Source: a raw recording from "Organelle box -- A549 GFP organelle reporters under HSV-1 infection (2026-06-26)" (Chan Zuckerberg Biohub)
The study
Live human A549 lung adenocarcinoma cells, each well carrying one GFP-tagged organelle marker, were left uninfected or infected with mCherry-tagged herpes simplex virus 1 at MOI 3 and imaged on a spinning-disk confocal.

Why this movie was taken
It is one of nine uninfected control fields from well A5 with this marker, for comparison with 32 infected fields from wells B5 and C5. It was not chosen for what it shows. No virus was added here. Top left: GFP-tagged G3BP1 (a marker for stress granules), a maximum projection that may not span the cells' whole depth. Top right: label-free phase, one plane. Bottom left: the channel for the virus's mCherry, which fills infected cells, one plane. Bottom right: Hoechst (DNA), one plane. Seven frames, at 0, 3, 6, 9, 12, 15 and 18 h after virus was added to the infected wells; 0.352 µm per pixel. Cells can move, divide or detach unseen between frames. Contrast is fixed, with gamma 0.7 on the fluorescence; the brightest parts can saturate. Bleaching, drift and focus are not corrected. Fields of one well may overlap.

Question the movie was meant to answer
Without virus, how do the G3BP1 signal, the cells and their nuclei look over 18 h, and does any of it change?

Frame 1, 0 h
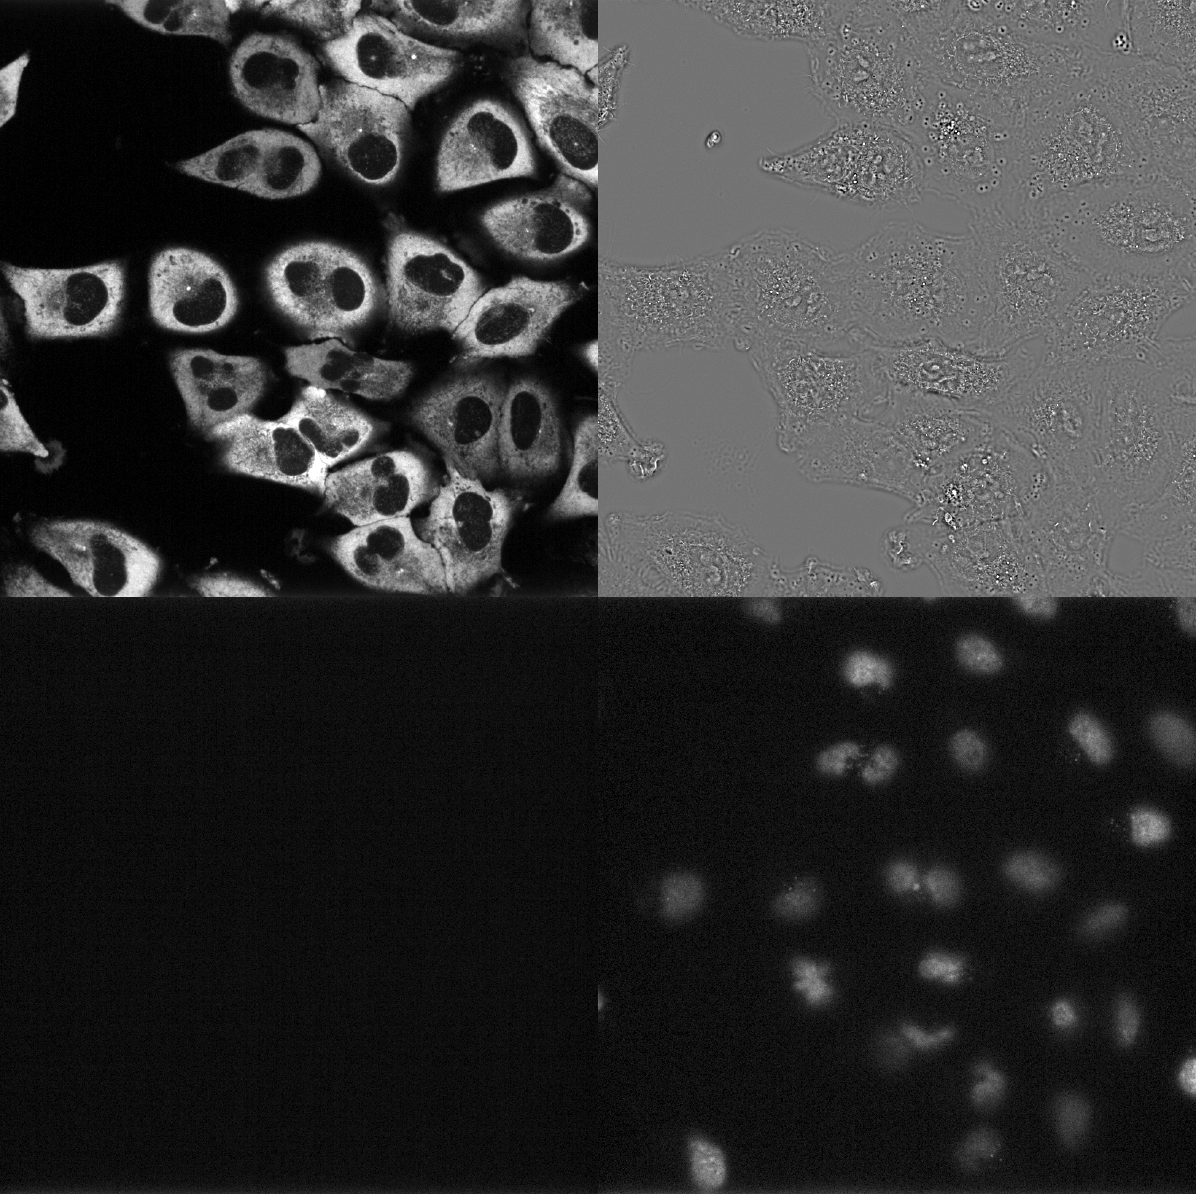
These A549 cells carry GFP-tagged G3BP1, an RNA-binding protein that reports whether translation is under stress. From other work, G3BP1 stays dispersed in the cytoplasm while ribosomes are busy on mRNA. When initiation stalls, for example through eIF2α phosphorylation by PKR, the released mRNA drives G3BP1 to condense into stress granules. Herpes simplex virus both triggers and suppresses this response, so these uninfected cells set the baseline against which granules or cell damage in infected wells can be judged.

At the start the cells look unstressed: G3BP1 fills the cytoplasm smoothly and is largely kept out of the nuclei, with none of the many scattered granules expected of a stress response. Many cells hold one or a few small bright dots, often beside the nucleus; these could be tiny granules or G3BP1 gathered near the centrosome, which this marker alone cannot decide. Brightness differs between neighbours, probably reflecting unequal expression and cell thickness. The cells lie flat and spread, in contact on one side and bordering open substrate on the other. Phase shows thin margins reaching well beyond the G3BP1 signal, so only about a quarter of the field is truly bare. Many have lobed, paired or fragmented nuclei, seen as sharply bounded gaps in G3BP1 and matching Hoechst shapes, suggesting earlier faulty divisions rather than current mitosis. The mCherry channel is empty, as expected without virus.

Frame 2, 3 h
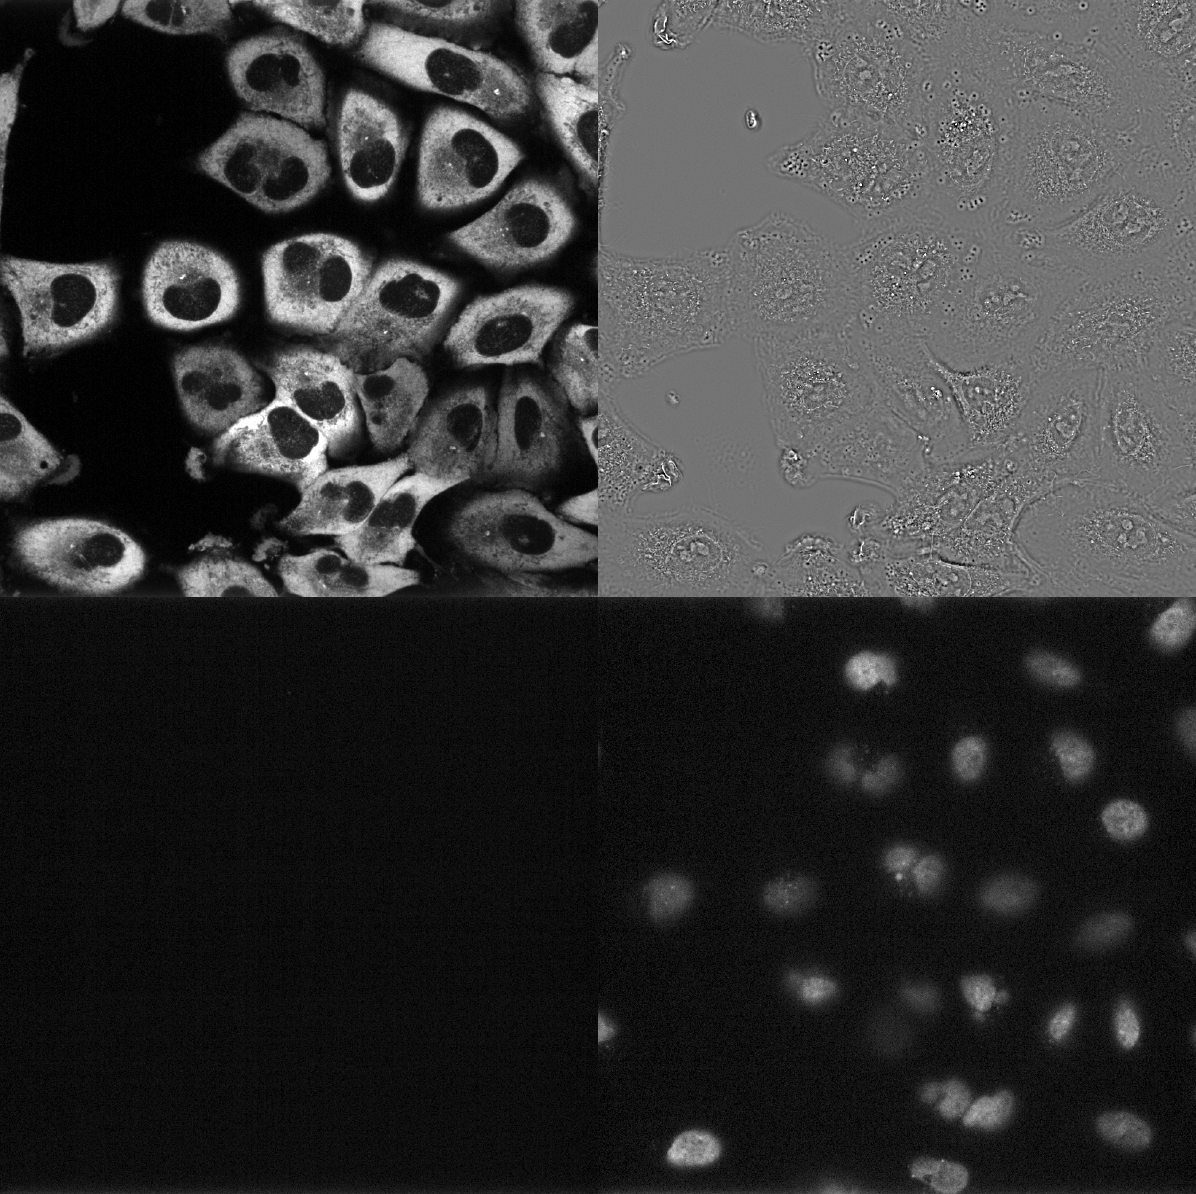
The cells keep crawling and reshaping while their translation state appears unchanged. G3BP1 remains smooth across the cytoplasm, with no cell filling with scattered granules, so three more hours of culture and imaging have not set off a visible stress response.

Small G3BP1 dots are about as numerous as at the start, still only one or a few in a cell. Several lie beside the nucleus or in its indentation, and some are close pairs. That placement would suit a centrosome, but without a centrosome marker this is a guess, and very small granules remain possible. Their steady number gives no sign of granules starting to assemble.

The tapered cell with two nuclei has spread into a broader shape, and the crowded lower cells have elongated and rearranged, probably through actin-driven protrusion and exchange of contacts. Bare substrate shrinks only from about 23% to 17% of the field as edge cells spread, so this is local shuffling and spreading rather than coordinated advance. Nuclei stay lobed or paired, without clear mitotic figures, and the mCherry channel stays empty.

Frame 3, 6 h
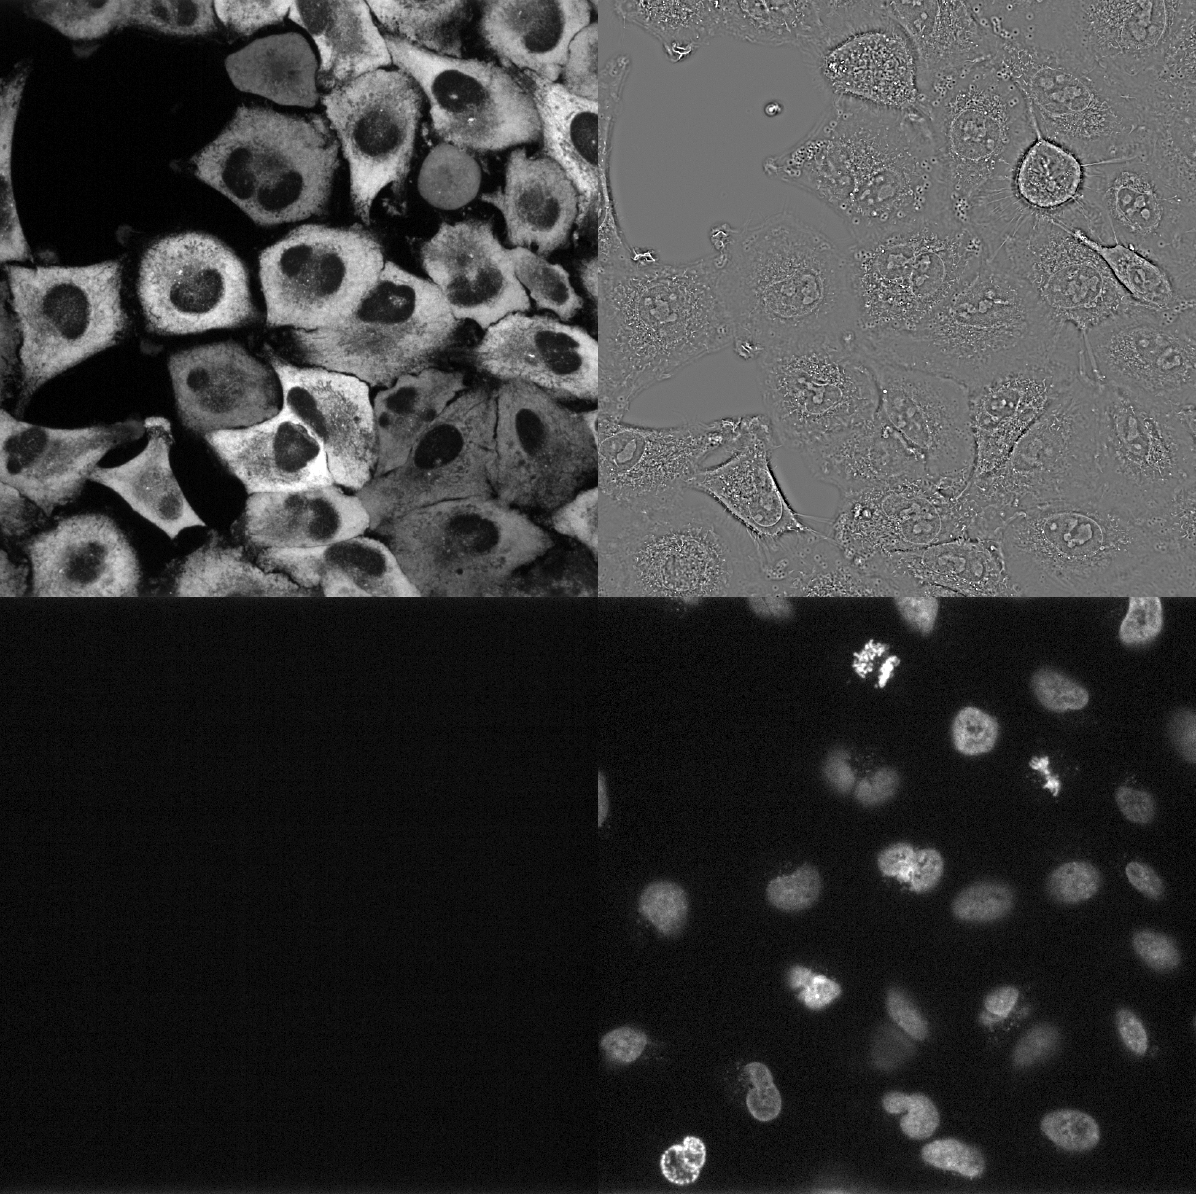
Several cells have entered or approached mitosis, so this control population is cycling. A cell with a lobed nucleus at 3 h now has condensed chromosomes in two uneven masses, either early anaphase or a disorganised prometaphase; lobed nuclei therefore do not rule out cell-cycle entry. A second has rounded up on retraction fibres around an irregular chromosome bar, probably prometaphase or metaphase. Near the lower left, chromatin has condensed into bright clumps around the nuclear rim while G3BP1 still outlines a nucleus, which fits prophase.

In the first two, G3BP1 spreads almost evenly through the cell, as expected once the nuclear envelope breaks down, without stress granules. They look dimmer than many neighbours, though the projection may miss part of their height.

Interphase cells keep smooth G3BP1 with only occasional dots near the nucleus. Spreading cells and a newly seen spindly cell narrow the lower gap, and mCherry stays absent.

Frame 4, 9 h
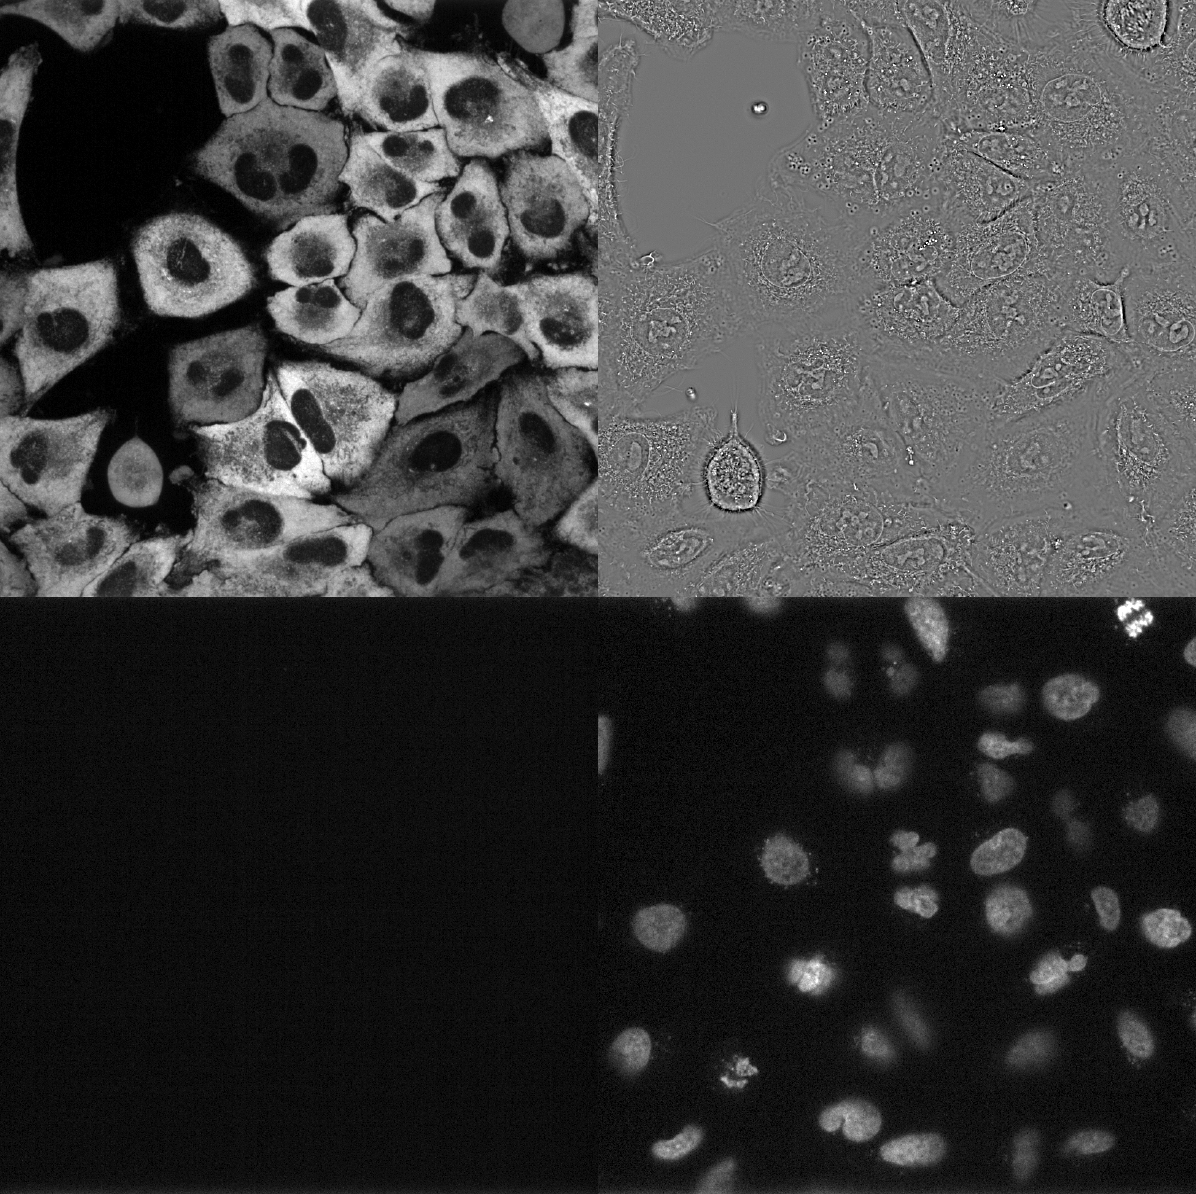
The control population keeps dividing without a stress response. Where the uppermost mitotic cell stood, two smaller adjoining cells now exclude G3BP1 from re-formed nuclei, so it probably completed division. Pairs also occupy the places of the other rounded cell, the prophase-like cell and an interphase cell with a double-lobed nucleus, probably their daughters, although the divisions themselves were missed.

Several apparent daughters have lobed or multipart nuclei. This supports faulty segregation or uneven envelope reassembly as a source of the lobed shapes, which can therefore be recent rather than only inherited from older divisions.

New mitoses have begun. The spindly cell in the gap has apparently rounded up on a retraction fibre with scattered condensed chromosomes, resembling prometaphase, and a cell at the upper edge holds two parallel chromosome masses, fitting anaphase. Both show even G3BP1.

Interphase cytoplasm lacks widespread granules. One cell near the large gap has a few perinuclear dots and a thin line across its nucleus, probably G3BP1 in an envelope fold. The mCherry channel remains empty.

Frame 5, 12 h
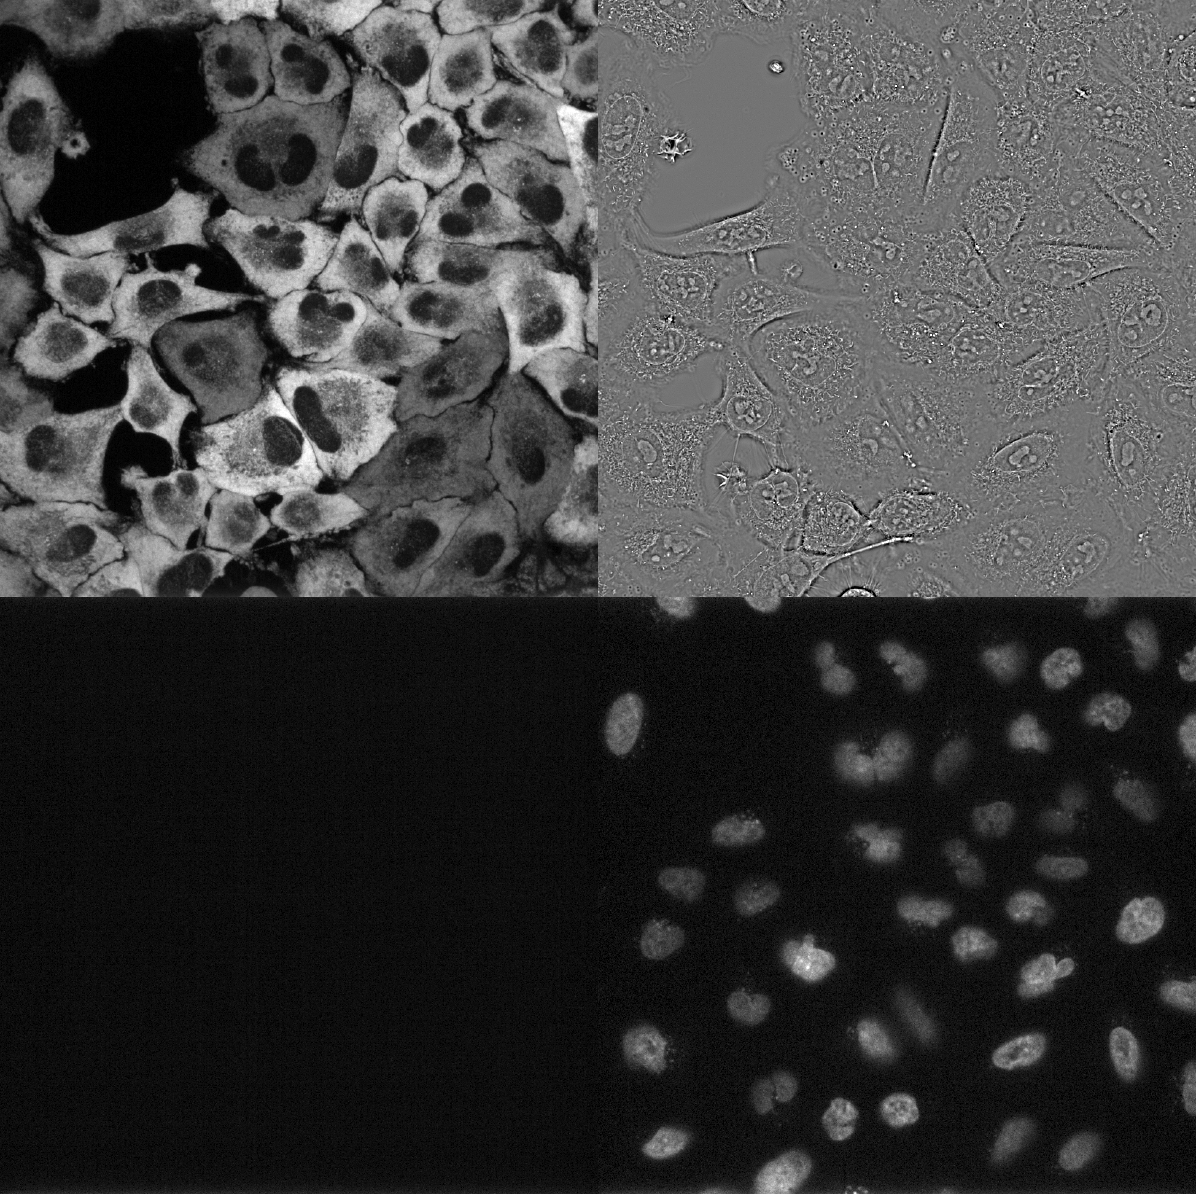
The control population has gone through another round of division, and its G3BP1 still shows no stress response. Smaller cells replace several single cells, including the one with the nuclear line and its left-hand neighbour. Others stand around the sites of the rounded prometaphase cell and of a neighbour with a kidney-shaped nucleus. They are probably daughters, although all these divisions fell between frames and some cells may have crawled in; visible nuclei rise from about 40 to 47. Lobed nuclei recur among them, as before. A cell at the lower edge has rounded up on retraction fibres and may be in mitosis, but only its rim and a few Hoechst spots lie inside the field, so its chromosomes cannot be judged. No cell fully in view is clearly mitotic.

Several small cells show greyer nuclei, more likely from cytoplasm above or below captured by the projection than from G3BP1 entering the nucleus. The earlier perinuclear dots have no clear counterpart in the probable daughters, so they did not herald granule formation.

The new cells spread and bridge the open substrate, splitting it into smaller holes with smooth, inward-curving edges, probably under actomyosin tension between adhesions. The large binucleate cell remains undivided, and mCherry is absent.

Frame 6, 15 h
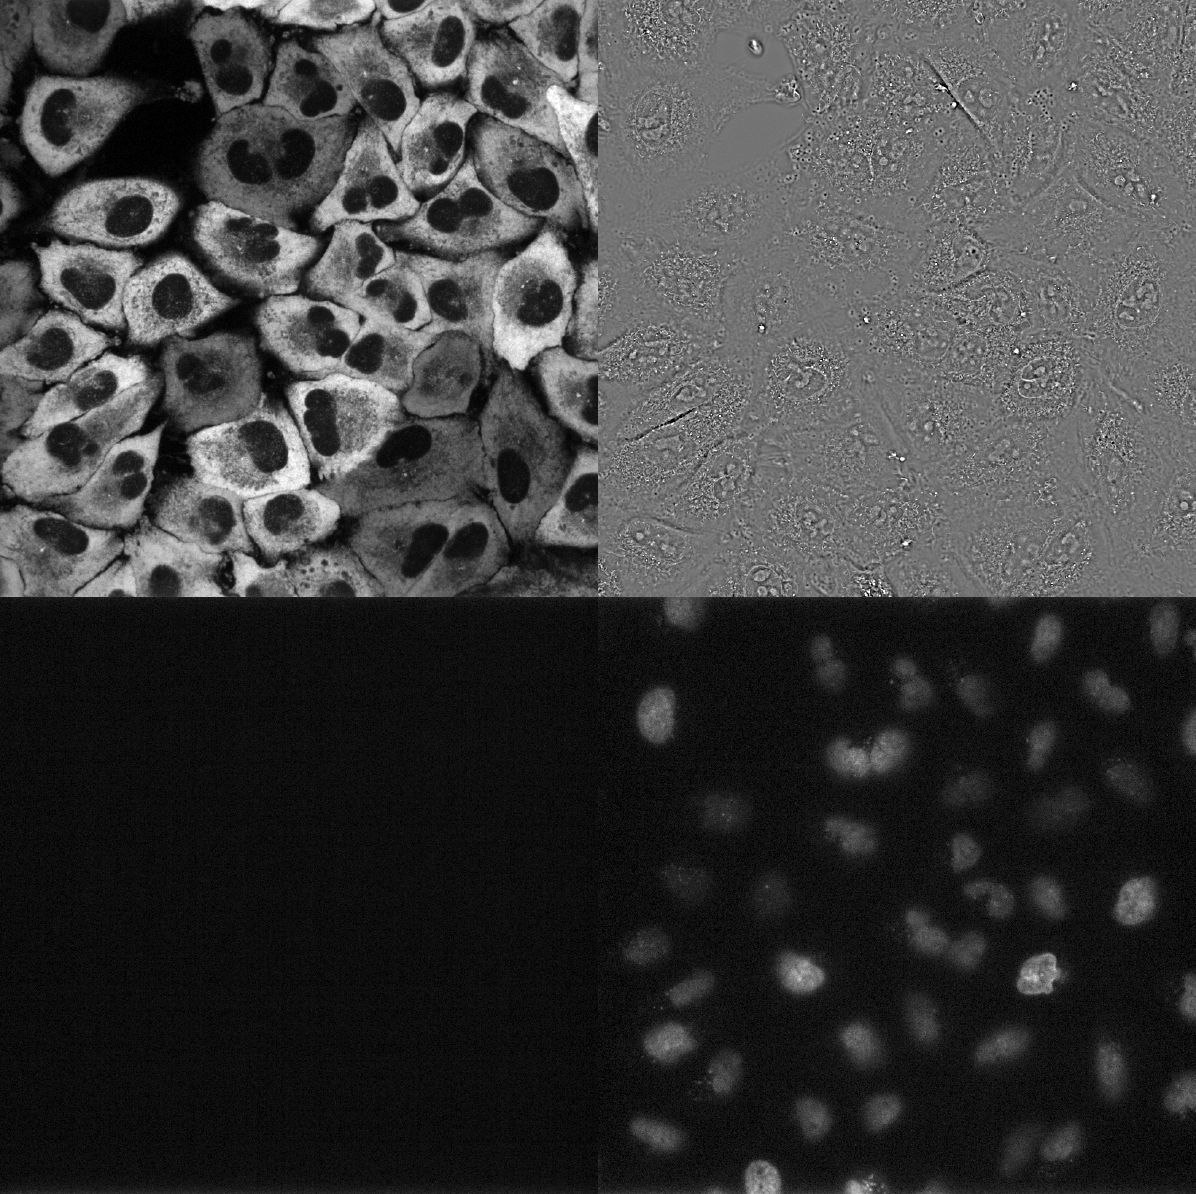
The population is closing its open substrate mainly by crawling and spreading, still without a stress response. Cells at the lower left have become elongated and packed side by side where there were holes, and in phase only remnants of the large upper gap remain. Nuclear number looks roughly unchanged, so new division probably contributed little.

G3BP1 stays diffuse, with a few dots near some nuclei. Nearly all nuclei now exclude it sharply, while Hoechst is blurred and thin lamellae seen in phase lack signal. The optical sections probably sit higher, missing basal cytoplasm, which supports the earlier reading of the grey nuclei as a sampling effect.

One dim cell right of centre has shortened from its elongated shape; its Hoechst is bright and sharp, and G3BP1 barely marks its nucleus. It is in interphase: phase still shows a nuclear outline with nucleoli, and the same cell already had G3BP1 signal across much of its nucleus at 9 and 12 h. Probably its nucleus lies at a different height, with cytoplasm above or below it in the projection. A lower-edge cell contains round spaces without G3BP1, probably vacuoles or lipid droplets. The binucleate cell remains undivided, and mCherry is absent.

